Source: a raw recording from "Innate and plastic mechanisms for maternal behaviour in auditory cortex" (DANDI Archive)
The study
Mouse pups away from the nest emit ultrasonic distress calls, and virgin females can learn to retrieve them while co-housed with a mother and litter. The authors image calcium in excitatory or inhibitory neurons of female auditory cortex while playing tones, pup calls or calls morphed in tempo, to ask how much call sensitivity is innate and how experience and oxytocin shape it.

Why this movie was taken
NV36 (C57BL/6) was imaged as a naive virgin, at first retrieval, and 24 and 48 h later; this is the 48 h session. Two-photon imaging in vivo of a calcium indicator (type not recorded) in excitatory neurons; a cell brightens as calcium rises with firing. Calls with changed intervals between syllables were played, but sound times are not stored. The session name includes 61f and 71b, listed as prototype calls. One grey panel, 230 frames at about 3.9 per second, 0 to 58.62 s, an excerpt of a longer recording. A 5-frame (1.3 s) running mean and slight smoothing blur fast changes; flickering grain is photon noise. Motion and bleaching are uncorrected, contrast is fixed, scale is unknown, and the picture may be rotated or mirrored.

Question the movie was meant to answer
Do excitatory neurons change their calcium signal while tempo-morphed pup calls are played, and if so which cells and when?

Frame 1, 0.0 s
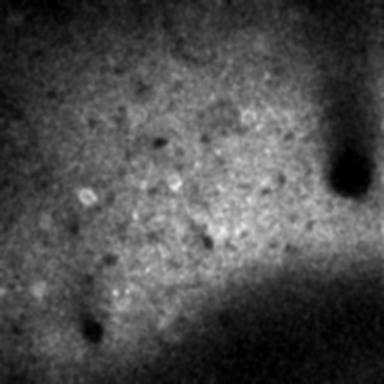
Excitatory neurons of the auditory cortex, in a female that began retrieving pups about two days ago, sit here in a dense felt of their own and their neighbours' dendrites and axons. That neuropil, filled with indicator, gives the diffuse, mottled glow between cells. When a neuron fires, calcium enters through voltage-gated channels and binds the indicator, then is pumped out over hundreds of milliseconds to seconds, so brightness is a slow, smoothed trace of spiking. Known work shows that sound-evoked firing in this cortex is typically sparse, and that pup-call responses can broaden to altered tempos with maternal experience; this recording probes whether that holds for individual cells here.

At the start most somata barely rise above the neuropil. A few stand out as rings, because the indicator fills the cytoplasm and is largely kept out of the nucleus; the clearest lies by itself in the dimmer tissue, with another near the centre of the field. One frame cannot separate recent firing from high resting calcium or strong expression. Blood vessels contain no indicator, so they probably make the small dark gaps and the large round void, while the broad dark flank is probably shadow from a surface vessel or unlabelled tissue.

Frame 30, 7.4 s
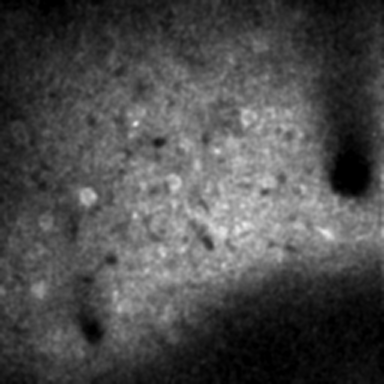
One excitatory neuron fired strongly while most of its neighbours stayed quiet, the sparse activity expected in this cortex. This cell, between the isolated and central ring cells, was lost in the neuropil at the start. It appeared as a faint ring at 1.3 s, was intensely bright from 2.0 to 3.6 s, then dimmed by 4.9 s and was nearly gone by 7.4 s. A bulge on the side facing the central ring cell lit with it and stayed bright slightly longer. That is probably a burst of spikes loading the cytoplasm with calcium, then clearance by pumps.

Small spots, much narrower than somata, flared too. One brightened at 3.6 s and again at 6.1 s, and another near the dark flank peaked at about 3.8 s. Three more between the elongated vessel gap and the flank then rose together at about 4.4 s and faded by about 6 s, as branches of one neuron or processes with shared drive would. A thin curved process beside the large void lit by 6.1 s. These are probably dendrites, cut across or lying in the plane, of neurons whose somata lie elsewhere, though axons are possible.

The two ring cells noted earlier held steady, which favours high resting calcium or expression over recent firing. Without sound times, none of this can be tied to a call.

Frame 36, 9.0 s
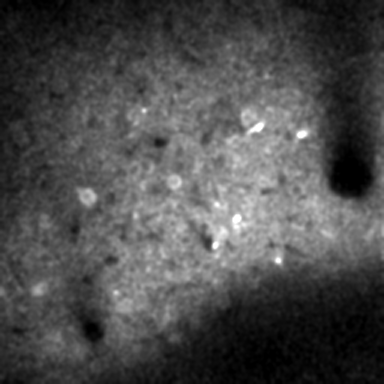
Calcium signals rose in several thin processes while the somata stayed quiet, so this looks like dendritic activity from neurons whose cell bodies lie outside the plane. A close pair of spots near the elongated vessel gap brightened first, from about 7.7 s. A short oblique process touching a ring-shaped soma and a compact spot toward the large void followed at 8.2 to 8.4 s, and a spot at the dark flank by 8.7 s. That soma did not brighten strongly with the process against it, so the process probably belongs to another neuron.

Three of these sites, two by the elongated gap and the one at the dark flank, are the same three that flared together at about 5 s. Their joint return makes branches of one neuron, or processes sharing an input, more likely than chance overlap, though they are not perfectly synchronous this time and the running mean blurs their order.

Tissue movement is a weaker explanation here. The surrounding texture and the position of the field stayed almost constant while the processes brightened, so most of this is probably real calcium entry. No call response can be assigned.

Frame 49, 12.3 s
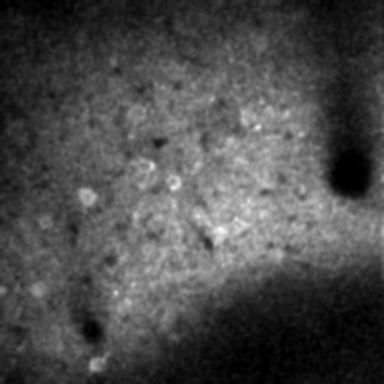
One excitatory neuron near the field's edge, beyond the small round vessel gap, probably fired a short burst. Its soma was a faint ring at 10.0 s, bright with a stubby process by 10.8 s, strongest at about 11.3 s and fading from about 11.8 s. Fast rise and slower fall suit spike-driven calcium entry, then clearance. Thin lines running past the gap also showed at 10.8 to 11.3 s and may be its dendrites.

The bright processes stayed lit until about 10 s, then dimmed nearly together, with only a remnant by the ring-shaped soma at 12.3 s. Shared dendritic activity ending would look like this. The tissue texture did change slightly between about 10 and 11 s, so a brief depth shift may have revealed the thin lines. It came after the processes had already brightened and ended while the edge cell was still bright, so it does not explain either of them well.

Between the isolated and central ring cells, the neuron that burst at about 3 s shows its rim again from 11.3 s, much weaker: modest firing or regained focus. A call response remains untestable.

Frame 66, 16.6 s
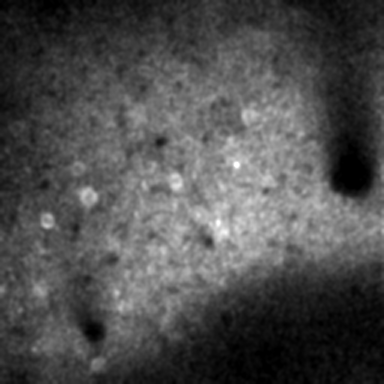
The neuron between the isolated and central ring cells fired again, this time less strongly than at 3 s. Its rim, already back by 12.3 s, brightened at 13.1 s, was bright at 13.8 to 14.3 s, with the side facing the central cell brightest, and had fallen to a faint ring by 15.1 s. The tissue slipped sideways at about 12.5 to 13.5 s, by well under a tenth of a soma's width, but the transient peaked after it had returned and the central ring cell did not rise with it, so spike-driven calcium entry fits better than movement. Two transients about 11 s apart in the same cell could be repeated responses or spontaneous bursts; without sound times they cannot be separated.

Other cells changed as well. The isolated ring cell and a stub against it brightened modestly at about 14.6 s, perhaps a few spikes with its dendrite, or refocusing after the slip. The edge cell, nearly cleared by 15 s, rose again weakly by 16.6 s. The small soma beyond the isolated ring cell was faint at 15.9 s and a bright ring at 16.6 s, probably starting a transient.

Probable dendrites flared independently: spots near the elongated vessel gap and the dark flank around 14 to 15 s, and a compact spot in the dense neuropil from 15.9 s. These staggered events favour separate sources over one shared drive.

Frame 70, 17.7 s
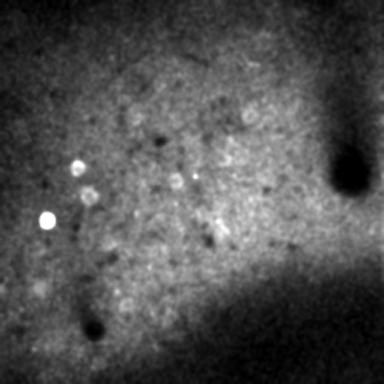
Two neighbouring excitatory neurons fired almost together, the first clear co-activation of somata here. The small soma beyond the isolated ring cell, already rising at 16.6 s, became intense at 16.9 s and filled in solid from 17.2 s, probably a strong burst; display saturation hides its peak, though its saturated area was still growing. A second soma, on the other side of the isolated ring cell, went from a faint ring at 16.6 s to a bright one by 17.2 s and stayed high.

The tissue moved at the same moment: the field slid sideways by less than a tenth of a soma's width and its texture changed from about 16.6 s. Movement cannot fake these two rises, since the isolated ring cell lying between them barely changed and one soma went from faint to saturated. It does mean that arousal or body movement joins shared input, perhaps a sound, and coincidence as a possible reason for the pair. The running mean blurs their order.

The compact neuropil spot faded by 17.4 s, while another beside the central ring cell strengthened from 16.9 s, probably separate dendrites. The edge cell also dropped out and a faint ring cell appeared near the dark flank by 17.4 s, and for those the depth shift is a sufficient explanation.

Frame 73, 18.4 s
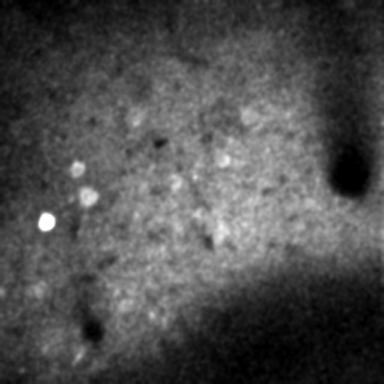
The co-active pair has diverged. The soma next to the isolated ring cell that joined second is already dimming from about 18.2 s, consistent with calcium being cleared after a short burst. The small soma on the other side stays at display saturation, probably because it fired more or longer, although saturation would hide an early decline.

The isolated ring cell between them now looks filled and about a third brighter above its surroundings than at 17.7 s. A modest burst of its own is possible, since the central ring cell did not rise with it. The tissue is still displaced in depth after the movement at 17 s, however, and a plane moved off the nucleus and into cytoplasm would also fill the ring, so I would not firmly count this as a third active neuron.

The spot beside the central ring cell faded, while a soma-sized patch between the central ring cell and the large void and an oblique process beyond the round vessel gap emerged by 18.2 to 18.4 s. Local activity or refocusing could explain each.

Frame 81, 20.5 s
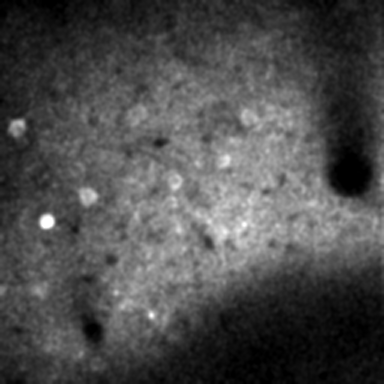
More somata joined just as the co-active pair were clearing calcium, so these excitatory neurons are firing in turn rather than as one lasting ensemble. One newcomer, in the dim tissue at the field's edge beyond the isolated ring cell, was a barely visible ring at 19.7 s and bright by 20.2 to 20.5 s, probably starting a spike-driven transient. The soma-sized patch between the central ring cell and the large void was strongest at about 19.5 s and is only beginning to fade, so it is probably another neuron carrying a slow calcium load. The second soma of the pair was almost lost by 20.2 s. The small soma still saturates the display, but its saturated area has roughly halved since 18.4 s. Its calcium is therefore probably falling too, from a higher peak.

The isolated ring cell stayed raised to about 19.2 s, then declined while its darker centre returned. That course suits either a modest transient or focus slowly recovering, because the surrounding texture was also returning toward normal over these two seconds.

A compact spot near the dark flank, visible from about 18 s, strengthened to 20.2 s, probably a dendrite, while the oblique process beyond the round vessel gap faded. Whether a call drove any of this remains unknown.

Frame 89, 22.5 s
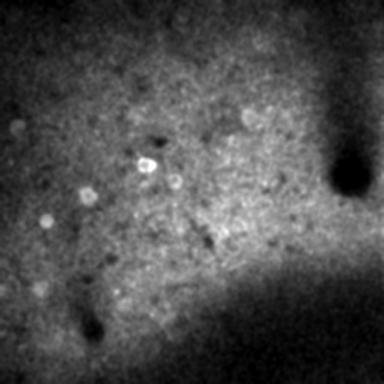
The neuron between the isolated and central ring cells starts its third burst while the others clear their calcium, continuing the staggered activity. Its soma was indistinct at 21.5 s, a faint ring at 21.8 s and intense by 22.3 to 22.5 s, with its darker nucleus still visible. It sits exactly where the transients at 3 and 14 s arose, with the same brighter side facing the central cell, so this is the same neuron firing again after a further nine to ten seconds. Both neighbouring ring cells stayed steady, so a spike burst fits better than movement.

The newcomer at the edge faded from about 21.2 s and was faint by 22.3 s, a brief transient. The soma-sized patch toward the large void also lost most of its signal by 22.5 s. The small soma dropped out of saturation at about 21.5 s and kept dimming, a decline over seconds that probably reflects a large calcium load. It now looks solid even unsaturated, so the plane probably misses its nucleus, or indicator has entered it.

The compact spot near the dark flank also faded. No call can be assigned.

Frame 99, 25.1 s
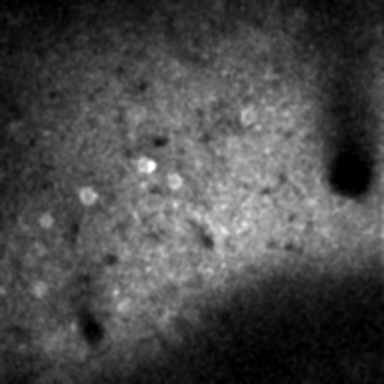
The neuron between the isolated and central ring cells completed a strong spike-driven transient, its largest and longest so far, and its decline may involve two sources. The ring and the compact bulge against it merged at display saturation from 23.0 to 24.3 s, hiding the peak. By 24.6 s they separated again: the ring with its darker nucleus dimmed first, while the bulge was still intense at 25.1 s, as it was around 5 s. The bulge could be a second, overlapping neuron or the base of a dendrite clearing calcium differently. It could also simply be the brighter part of one cell, which would leave saturation later.

No new soma clearly joined. The small soma kept clearing calcium to a faint outline, and the edge newcomer was lost in the neuropil by about 24.6 s.

A thin process running from the elongated vessel gap toward the dark flank was clearest around 23.8 s, then faded. It lies about where a spot flared near 3.8 s, so it is probably a dendrite active for a second time. The tissue moved little during this interval, so refocusing is the weaker explanation. No call can be assigned.

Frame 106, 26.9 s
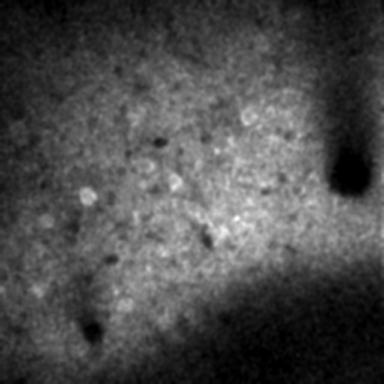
The strongly active neuron between the isolated and central ring cells finished clearing its calcium, and no other soma clearly began firing, so the run of staggered bursts has paused. The bulge, still intense at 25.1 s, had fallen to about half by 26.1 s and was almost level with the neuropil by 26.9 s, leaving faint adjoining outlines. That drop within a second or two suits calcium extrusion after firing stopped. The bulge lagged the ring by under a second but both returned to low levels, so two touching cells or one unevenly loaded cell remain possible.

The tissue is at its most stable here: the position of the field and its texture barely changed, and the isolated and central ring cells kept their brightness. The small fluctuations in the faint rings and gaps are therefore probably noise. The compact spot near the elongated vessel gap, growing from 26.4 s, is one of the three sites that flared together at 5 and 9 s. This time it brightened weakly and without clear partners, as a local dendritic signal or weak drive might.

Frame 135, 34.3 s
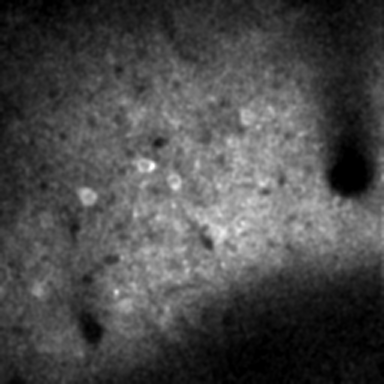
The excitatory neuron between the isolated and central ring cells fired again, ending the pause in somatic bursts. It was barely visible until a faint ring emerged by 33.0 s, and by 34.3 s its rim was bright around a still-dark nucleus, brightest on the side facing the central ring cell. That neighbour kept its outline and brightness meanwhile, so spike-driven calcium entry fits better than a depth shift. This is the same neuron as at 3, 14 and 23 s, and its weakest transient yet. Its recurrence at roughly ten-second intervals could reflect repeated sounds or spontaneous bursts, which cannot be separated here.

Before that, probable dendrites were active while somata stayed quiet. The spot near the elongated vessel gap had faded by 28.2 s. Separate spots flared at 29.4 s, and the strongest, toward the large void, persisted smaller until 31.7 s. A soma-sized patch beside a faint ring cell, beyond the small oval vessel gap that adjoins the recurring neuron, brightened sharply at 32.5 to 33.3 s and had nearly vanished by 34.3 s. The ring cell against it did not rise and the tissue was steady, so brief firing of a small or partly sectioned soma, or a thick dendrite, is more likely than refocusing. The small soma has faded almost into the neuropil.

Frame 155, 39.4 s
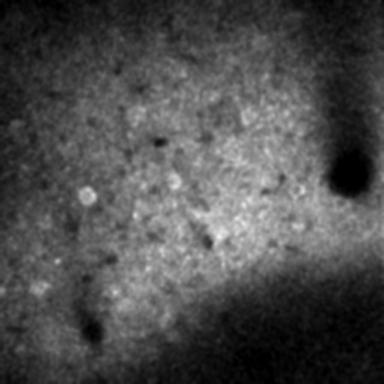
The neuron between the isolated and central ring cells has stopped firing and cleared its calcium. Its ring was already much dimmer at 35.1 s and nearly level with the neuropil by 36.1 s, a fall within about two seconds like its earlier decline, while both ring cells stayed visible. No other soma clearly fired a strong burst.

Activity instead appeared in probable dendrites, one after another. A compact spot near the large void's shadow was intense at 35.1 to 36.1 s and gone by 36.9 s. It is the spot that flared at about 9 s, here without the oblique process that accompanied it then, so the two need not be branches of one cell. A thin process between the elongated vessel gap and the dark flank then lit up at 37.6 to 38.7 s and had faded by 39.4 s. It lies where a process showed around 23.8 s.

The tissue moved between about 36.5 and 38 s, sliding sideways by less than a tenth of a soma's width while its texture changed. Refocusing is therefore a real rival for this second process and for the sharpening of the ring toward the void, although the process was brightest after most of the slip had reversed. Dendritic calcium entry remains plausible, because the same place lit earlier with the tissue still. No call can be assigned.

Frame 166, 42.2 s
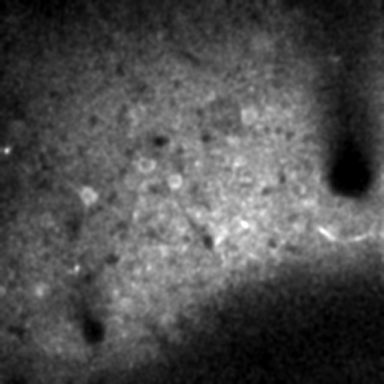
Probable dendrites dominate again, now with several lighting up in close succession while no soma clearly begins a strong burst. A compact spot between the central ring cell and the large void was intense at 41.0 to 41.7 s and nearly gone by 42.2 s, in the place where one flared at about 16 s. A short process beside the elongated vessel gap and a spot near it brightened from about 41.0 s and stayed lit.

A curved process below the large void was barely traceable at 41.7 s and intense in two stretches by 42.2 s. It lies where one flared at 6.1 s, so the same branch has probably been active twice, with calcium entering along much of its length.

Depth shift remains a rival: the tissue texture changed modestly between about 41 and 42.5 s. The ring newly visible beside the central cell marks the neuron that has burst repeatedly in this place, and it could be weakly firing or simply refocused.

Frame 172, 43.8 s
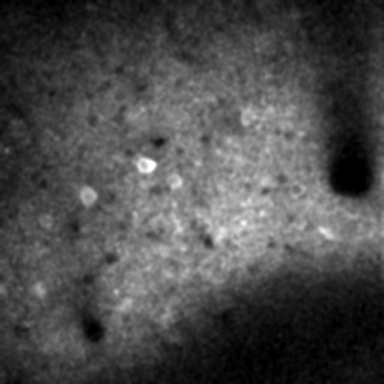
The excitatory neuron between the isolated and central ring cells has fired strongly again. This answers the doubt at 42.2 s: whatever refocusing added, its weak ring was the start of a real transient. The rim brightened from 42.5 s, became intense by 43.0 s and has stayed there, with the nucleus still dark, while the isolated and central ring cells did not rise with it. A sustained high signal suggests continuing spikes or slow clearance, though partial display saturation could hide an early decline. The side facing the central cell is again strongest. Onsets near 2, 13, 22.5, 33.5 and 42.5 s, all in the same neuron, are separated by about nine to eleven seconds, as regular sound presentation might produce, but spontaneous bursting could too.

The probable dendrites are meanwhile clearing calcium. The curved process stayed bright to about 43.0 s, then lost its far stretch before the nearer one dimmed. The spots by the elongated vessel gap weakened too, but the tissue was also settling back toward its usual depth, which may contribute.

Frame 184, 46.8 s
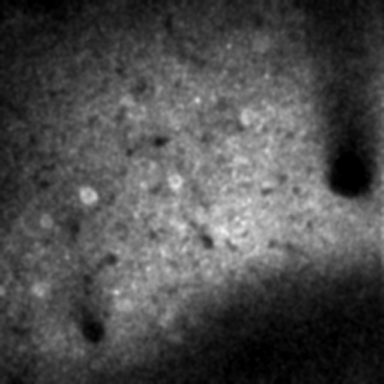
The excitatory neuron between the isolated and central ring cells stopped firing and cleared its calcium, and no other soma clearly began a burst. Its rim was still intense at 44.3 s, fell sharply through 44.8 s to a faint ring at 45.3 s, and was almost level with the neuropil by 46.8 s. The side facing the central cell remained visible last, but it had also been the brighter side, and the two fell to half their peaks within about a quarter of a second of each other. A touching second cell or a more heavily loaded part of one neuron both remain possible; this burst gives no clear sign of separate timing.

The remaining stretch of the curved process near the large void also lost its signal by 44.8 s, consistent with a dendrite clearing calcium.

The central and isolated ring cells became modestly brighter around 46 s. The tissue was steady, so a depth shift is not well supported; slight firing or chance fluctuation of the signal could explain it. A compact spot beyond the small oval vessel gap, on the side away from the isolated ring cell, appeared by 46.8 s and may be a dendrite beginning to respond.

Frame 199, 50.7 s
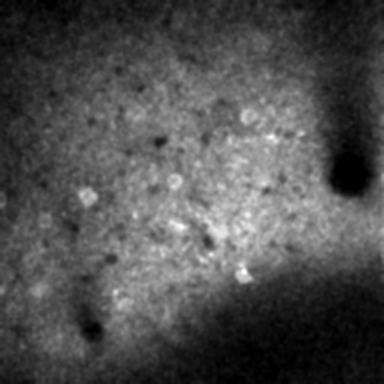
A new excitatory neuron beside the dark flank probably began a burst, ending the lull in somatic firing. Its soma was not distinguishable from the neuropil through 49.4 s, appeared at 50.2 s and was intense by 50.7 s with a short stub attached, probably the base of a dendrite sharing the calcium rise. The isolated and central ring cells stayed steady.

Before that, mostly probable dendrites were active. A short oblique process by the elongated vessel gap was bright at 47.6 s, had faded by 48.6 s, then brightened again from 50.2 s, suggesting two calcium entries about 3 s apart. The soma-sized patch beyond the small oval vessel gap, which flared at 33 s, flared again just as strongly, peaking at 47.4 to 47.9 s and gone by about 48.9 s. A repeat with the tissue steady supports real firing there, in a partly sectioned soma or a thick dendrite.

Spots toward the large void, from 49.4 s, include the one that flared at 9 and 35 s, and others lit below the elongated gap by 50.7 s. They may share input with the new soma. A modest change in tissue texture was developing by 50.7 s, so refocusing may contribute to the faintest of them. No call can be assigned.

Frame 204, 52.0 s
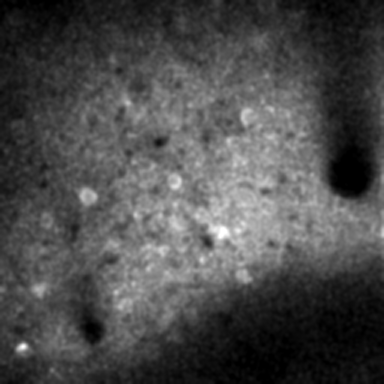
The excitatory neuron beside the dark flank fired only a brief burst: its soma and attached stub stayed bright to about 51.2 s, dimmed together from 51.5 s and were faint by 52.0 s. That shared decline supports the stub being part of the same cell, clearing calcium.

Two other sites took over as it faded. A soma-sized patch against the elongated vessel gap, diffuse at 50.7 s, rose from 51.2 s to bright by 51.7 s; it may be a neuron or a thick dendrite. A compact structure near the field's edge appeared at 51.2 s and was intense by 52.0 s. It lies several soma widths from the edge cell that fired at 11 s, so it is a different structure, probably a dendrite or a small slice of a soma. The patch beyond the small oval vessel gap, active at 33 and 48 s, also rose weakly by 52.0 s.

The oblique process was fading by 51.5 s, and the paired spots below the elongated gap peaked around 51 s before fading, suggesting separate dendritic inputs. The central and isolated ring cells held steady, but tissue texture shifted slightly around 51 s and then recovered, so refocusing may contribute locally. Whether calls drove this handover cannot be tested.

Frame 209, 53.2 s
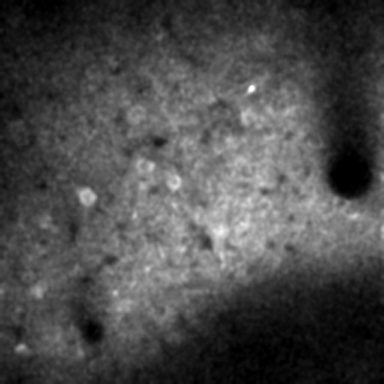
The excitatory neuron between the isolated and central ring cells is probably beginning another burst: its ring was barely outlined at 52.2 s, emerged from 52.7 s and was distinct by 53.2 s, again brighter on the side facing the steady central cell. If the rise continues, it would be this neuron's sixth, following onsets near 2, 13, 22.5, 33.5 and 42.5 s by a similar interval. That would strengthen the case for a regular drive, though not identify it as a call. The rise is still modest, and another faint ring cell nearer the field's far edge sharpened alongside it, so refocusing may contribute.

A compact spot beyond the ring cell toward the large void, absent at 52.5 s, became intense by 53.2 s, probably local calcium entry in a dendrite. Meanwhile the patch by the elongated vessel gap and the edge structure both dimmed, consistent with clearance. A faint process now trails from that patch toward the dark flank, where one was seen around 23.8 and 38 s, suggesting the same dendrite is lighting again unless a depth shift revealed it.

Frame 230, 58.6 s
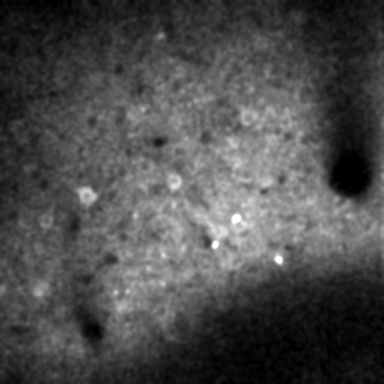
The excitatory neuron between the isolated and central ring cells completed the burst suspected at 53.2 s. Its rim was bright by 54.3 s and intense at 55.0 s, strongest toward the central cell, then dimmed by 55.8 s and was almost lost by 56.8 s as calcium was cleared. Both neighbours stayed visible without a matching rise. A sixth transient, with gaps of about 9 to 11 s throughout, strengthens the case for a regular drive, but without sound times that drive cannot be called a pup call.

Activity then passed to probable dendrites. As the spot toward the large void faded, two beside the elongated vessel gap emerged around 56.8 s and were intense from 57.9 s. One at the dark flank followed within about a second and was strongest at 58.6 s. These are the same three sites that flared together at 5 and again at 9 s. Three joint activations make branches of one out-of-plane neuron, or processes sharing an input, the likeliest reading, with small differences in onset that local input or noise could produce. Spots by the round gap and at the far edge peaked near 57.7 s and weakened, so they probably have another source. Steady texture and a steady central ring argue against depth shift.

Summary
Excitatory neurons of the auditory cortex load calcium when they spike and clear it over about one to several seconds, so indicator brightness gives a slow trace of firing. Over 58.6 s most somata stayed near neuropil level while a few fired strongly, often at different times. One neuron, between the central and isolated ring cells, burst six times, around 3, 14, 23, 34, 43 and 55 s, strongest at 3 and 23 s. Two neurons flanking the isolated ring cell rose together at 16.6–17.7 s, just as the tissue moved, but cleared at different rates. A soma-sized patch toward the large void followed (peak 19.5 s), then a dim-tissue cell (20.7 s). Briefer bursts came from the edge cell (11 s) and a cell by the dark flank (51 s), and a soma-sized patch beyond the small oval vessel gap flared at 33 and 48 s, then weakly at 52 s. The central ring cell stayed steady; the isolated one rose modestly near 14.6 and 18.5–19 s, both close to tissue movement. Small spots and processes, probably dendrites, flared between somatic bursts, several at the same sites more than once. Clear tissue movement was confined to about 13, 17–20 and 37 s, with lesser changes at other times.

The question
This movie answers only partly. Some excitatory neurons clearly changed their calcium during the recording: the pair flanking the isolated ring cell at 16.6–17.7 s, and above all the recurring neuron between the two ring cells. Steady neighbouring ring cells make movement an unlikely cause. Whether calls drove these changes, or whether any neuron distinguishes tempos, cannot be answered, because sound times are absent. The roughly ten-second recurrence is compatible with repeated sounds but does not show them, activity across the rest of the field did not follow that rhythm, and one session cannot show an effect of maternal experience.

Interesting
1. The recurring neuron's rises came near 2, 13, 22.5, 33.5, 42.5 and 53.5 s, gaps of 8.7 to 11.3 s (mean 10.3 s), from one unchanging position. Six randomly timed bursts would seldom be so even, though this cell was singled out after the fact. In a recording of the same mouse a day earlier, the matching place, found from the same vessels and central ring cell, brightened near 12, 22, 33 and 54 s, with one off-beat rise near 19 s. This could be a reliable sensory response or a slow intrinsic rhythm. I am confident that one site made all six, only moderately that the same cell was seen on both days. Recovered stimulus times, silent periods and jittered intervals would test it.

2. The ring and its adjoining bulge rose together in every burst. The bulge fell later by about 0.8 s after the two saturated bursts, but by no more than about a quarter of a second in the others, and once slightly earlier. One unevenly loaded cell is therefore enough to explain it, though two touching neurons sharing input are not excluded. A depth stack with a structural label and faster unsmoothed traces would separate them.

3. Three spots, two by the elongated vessel gap and one at the dark flank, flared together near 5, 9 and 58 s while visible somata beside them were quiet. They are probably branches of one out-of-plane neuron, or processes sharing input. The curved process near the large void likewise lit at both 6–7 and 42–43 s. Local dendritic calcium entry or back-propagating spikes could cause this. Confidence is moderate that the sites repeat and low about the mechanism; sparse labelling with simultaneous soma–dendrite imaging would test it.

